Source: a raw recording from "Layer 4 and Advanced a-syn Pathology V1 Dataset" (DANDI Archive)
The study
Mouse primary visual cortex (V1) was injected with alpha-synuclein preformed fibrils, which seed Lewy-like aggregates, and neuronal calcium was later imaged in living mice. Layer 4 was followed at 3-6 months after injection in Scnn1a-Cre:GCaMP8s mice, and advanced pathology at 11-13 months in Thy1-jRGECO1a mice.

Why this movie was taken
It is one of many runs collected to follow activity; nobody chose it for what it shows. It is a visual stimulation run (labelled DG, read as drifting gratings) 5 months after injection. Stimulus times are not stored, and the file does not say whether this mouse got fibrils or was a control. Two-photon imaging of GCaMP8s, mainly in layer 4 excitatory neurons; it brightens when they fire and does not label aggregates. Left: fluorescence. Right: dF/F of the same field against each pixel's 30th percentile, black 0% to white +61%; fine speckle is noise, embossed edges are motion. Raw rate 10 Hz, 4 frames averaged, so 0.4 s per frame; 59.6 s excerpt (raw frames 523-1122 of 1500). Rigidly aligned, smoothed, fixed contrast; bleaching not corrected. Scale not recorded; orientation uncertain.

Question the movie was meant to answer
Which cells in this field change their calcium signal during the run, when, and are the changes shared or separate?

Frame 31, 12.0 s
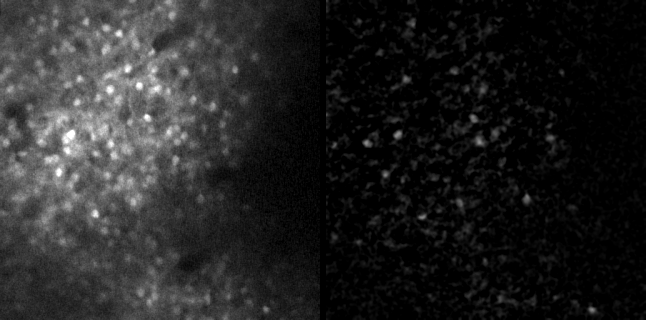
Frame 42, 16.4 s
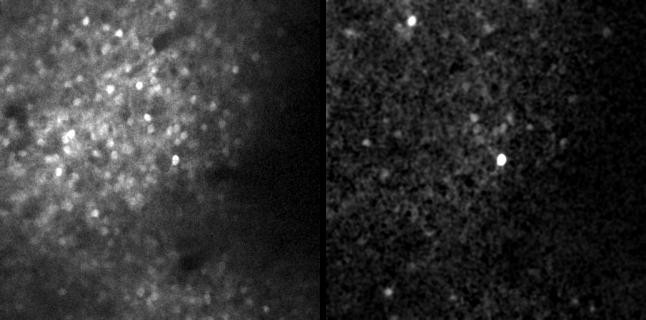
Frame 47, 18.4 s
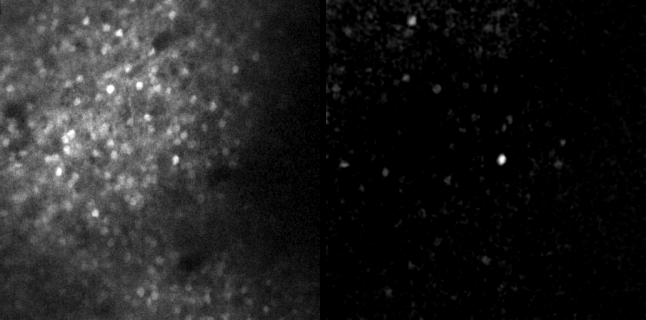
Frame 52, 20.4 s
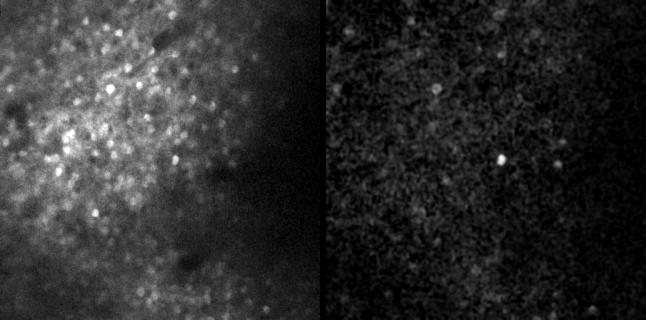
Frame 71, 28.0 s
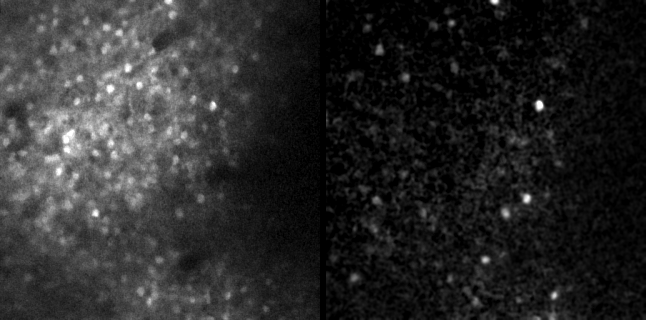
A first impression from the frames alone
The same three-cell central group reappears about 30 s later. Seen: the central neuron raised at 10.0 s and strong at 13.2-15.6 s occupies the same place as the one that surges at 40.4 s. The side-by-side pair above it, raised at 15.2 and 16.8 s, matches the pair raised at 43.2-45.6 s. The notes describe both episodes but do not link them. Relative strength changes: the central cell is far stronger the second time, and the top-of-field neuron that accompanied the first episode is not comparably active in the second. Established: V1 subsets repeat when a preferred stimulus returns, and cortical groups also recur spontaneously. Inference: a repeated stimulus condition or a recurrent local assembly could explain this; two episodes cannot separate them.

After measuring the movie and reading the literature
Two neurons co-fire twice; a third trails
The same three visual-cortex neurons do brighten in two periods about 30 seconds apart: two rise together, the third lags by about two seconds, and the many other cells active the first time do not come back more than chance predicts.

Do three neighbouring layer 4 neurons switch on together, go quiet, and switch on again as a group half a minute later? The deciding tests cannot be run: grating times are not stored, the same plane in a spontaneous run is not available, and the excerpt holds two episodes.

The cells are the same. Active-footprint centres agree within about 1.2 pixels and residual motion is under half a pixel. All three are active in both periods, about 9-18 s and 40-49 s. The top-of-field cell joins only the first (+38% against +1.5%). The claim that the central cell is far stronger the second time fails: peaks are +41% and +47%, means about equal. What changes is shape, several transients first and one plateau later.

The link between the cells is uneven. At zero lag, 1 of 3 pairs passes: the central cell and its upper-right neighbour correlate at 0.67, more than in any of 135 circular shifts, and at 0.60-0.65 with either episode removed. Yet 39% of shifted fields contain some local pair that strong, so this pair is not exceptional by itself; the field's 7 such pairs among 354 are. The upper-left cell fails at zero lag (p=0.14 and 0.16). Allowing a lag, it follows the central cell by 2 s (1.6 and 2.4 s in the two episodes), better than every shift and all 102 other cells. That test was run late and rests on two episodes. Joint activity of the trio beats shifts (p=0.014), but the trio was chosen by eye, and on a detrended test shifted data usually contain an equal triple. Activity outside the two episodes, such as the central cell at 33-36 s, was left out of the finding.

A returning grating should bring back more of the first group. Of 27 first-period cells 3 were among 9 active later, 2.3 expected. The same type of test does detect a returning set in another run of this mouse. This weakens the stimulus reading without excluding it, because V1 responses vary between trials (PMC5955581).

Splicing, focus and motion are unlikely. Four-frame averaging cannot make seconds-long events or a 2 s lag. The trio cannot be followed elsewhere: the other 5-month run overlaps the area but shows mostly different cells, perhaps at another depth (inference).

Best reading: ordinary V1 activity with two coupled cells and a loosely coupled, lagging third. The cause is untested. Recurring V1 ensembles are already described in layer 2/3 (PMC8376248). The record does not mention this case, no paper was found, and nothing here bears on alpha-synuclein.

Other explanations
(1) A repeated grating sequence re-drove tuned cells, A preferring a slightly later stimulus, about 20%. For: grating run; A's lag is similar both times. Against: 3 of 27 cells return against 2.3 expected, and the top neuron is silent. Trial variability keeps it alive; stimulus times missing.
(2) A true recurrent three-cell assembly or sequence, about 8%. For: joint frames p=0.014, lagged C-A and B-A links. Against: A is not tied at zero lag (p=0.14, 0.16); chosen by eye; equally good local triples in 91% of shifted fields on the detrended test; two episodes only.
(3) Coincidence of independent slow bouts, about 8%. For: C-B look-elsewhere 39%. Against: 7 of 354 local pairs against 0.5, and the lag test.
(4) Neuropil or whole-field fluctuation, about 3%. For: A's first-episode bumps partly follow neuropil; B correlates 0.33 with its ring. Against: ring subtraction keeps the events, C and B lie about 31 px apart.
(5) Motion, focus, repeated frames, about 1%. Shift <=0.45 px; texture correlation 0.97-0.99.
Fibril pathology: cannot be judged; injection not stated.

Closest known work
Nearest: PMC8376248 (Perez-Ortega 2021; opened, selected passages): recurring co-active ensembles in mouse visual cortex, spontaneous and grating-evoked. Same: repeated co-activity of V1 cells in two-photon calcium imaging. Differs: layer 2/3, known stimuli, 50 repeats, many sessions. What is left as new: only that one pair and a lagging third cell do so in layer 4 here, over two episodes.
PMC5955581 (Dechery & MacLean 2018; opened, passages): V1 grating responses vary strongly between trials; pair and triplet covariation measured. Differs: layer 2/3, stimulus-aligned, long recordings.
PMC4974656 (Ringach 2016; opened, passages): nearby V1 cells weakly clustered in tuning (length constant about 40 um). Differs: layer 2/3; no scale here.
PMC7092962 (opened, passages): about 90% of layer 4 cells respond to gratings, mean preferred response about 29% dF/F, similar in size to these events.
PMC8643497 (striatal fibril seeding, S1; opened, passages): pairwise correlations raised during whisking only. Differs: other area and injection site, no recurrence test.

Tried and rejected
My first draft called A's activity coincidental; a lag search went against that and the claim was changed. Tracking the trio into rec_16238904: a local offset (78,-20) gave a strong but wrong 'C' trace; at the better supported (87,-22) the overlay shows mostly different somata, so both trace sets were discarded. Regular 30 s cycle: no lag peak in population similarity. Focus drift: rejected. The detrended triple test is conservative because 30 s detrending suppresses sustained activity, so it is not used alone. Positive control for the population overlap test: rec_16238904 gave 15 shared cells with 3.9 expected (p=2e-9); those windows were picked from the similarity matrix. Processing: the 4-frame average (0.4 s) cannot create 5-9 s events or a 2 s lag but hides faster order; the percentile baseline and contrast affect only the right panel, and traces came from the left; saturation flattens A; the 60 s excerpt of a 150 s run limits episodes to two.

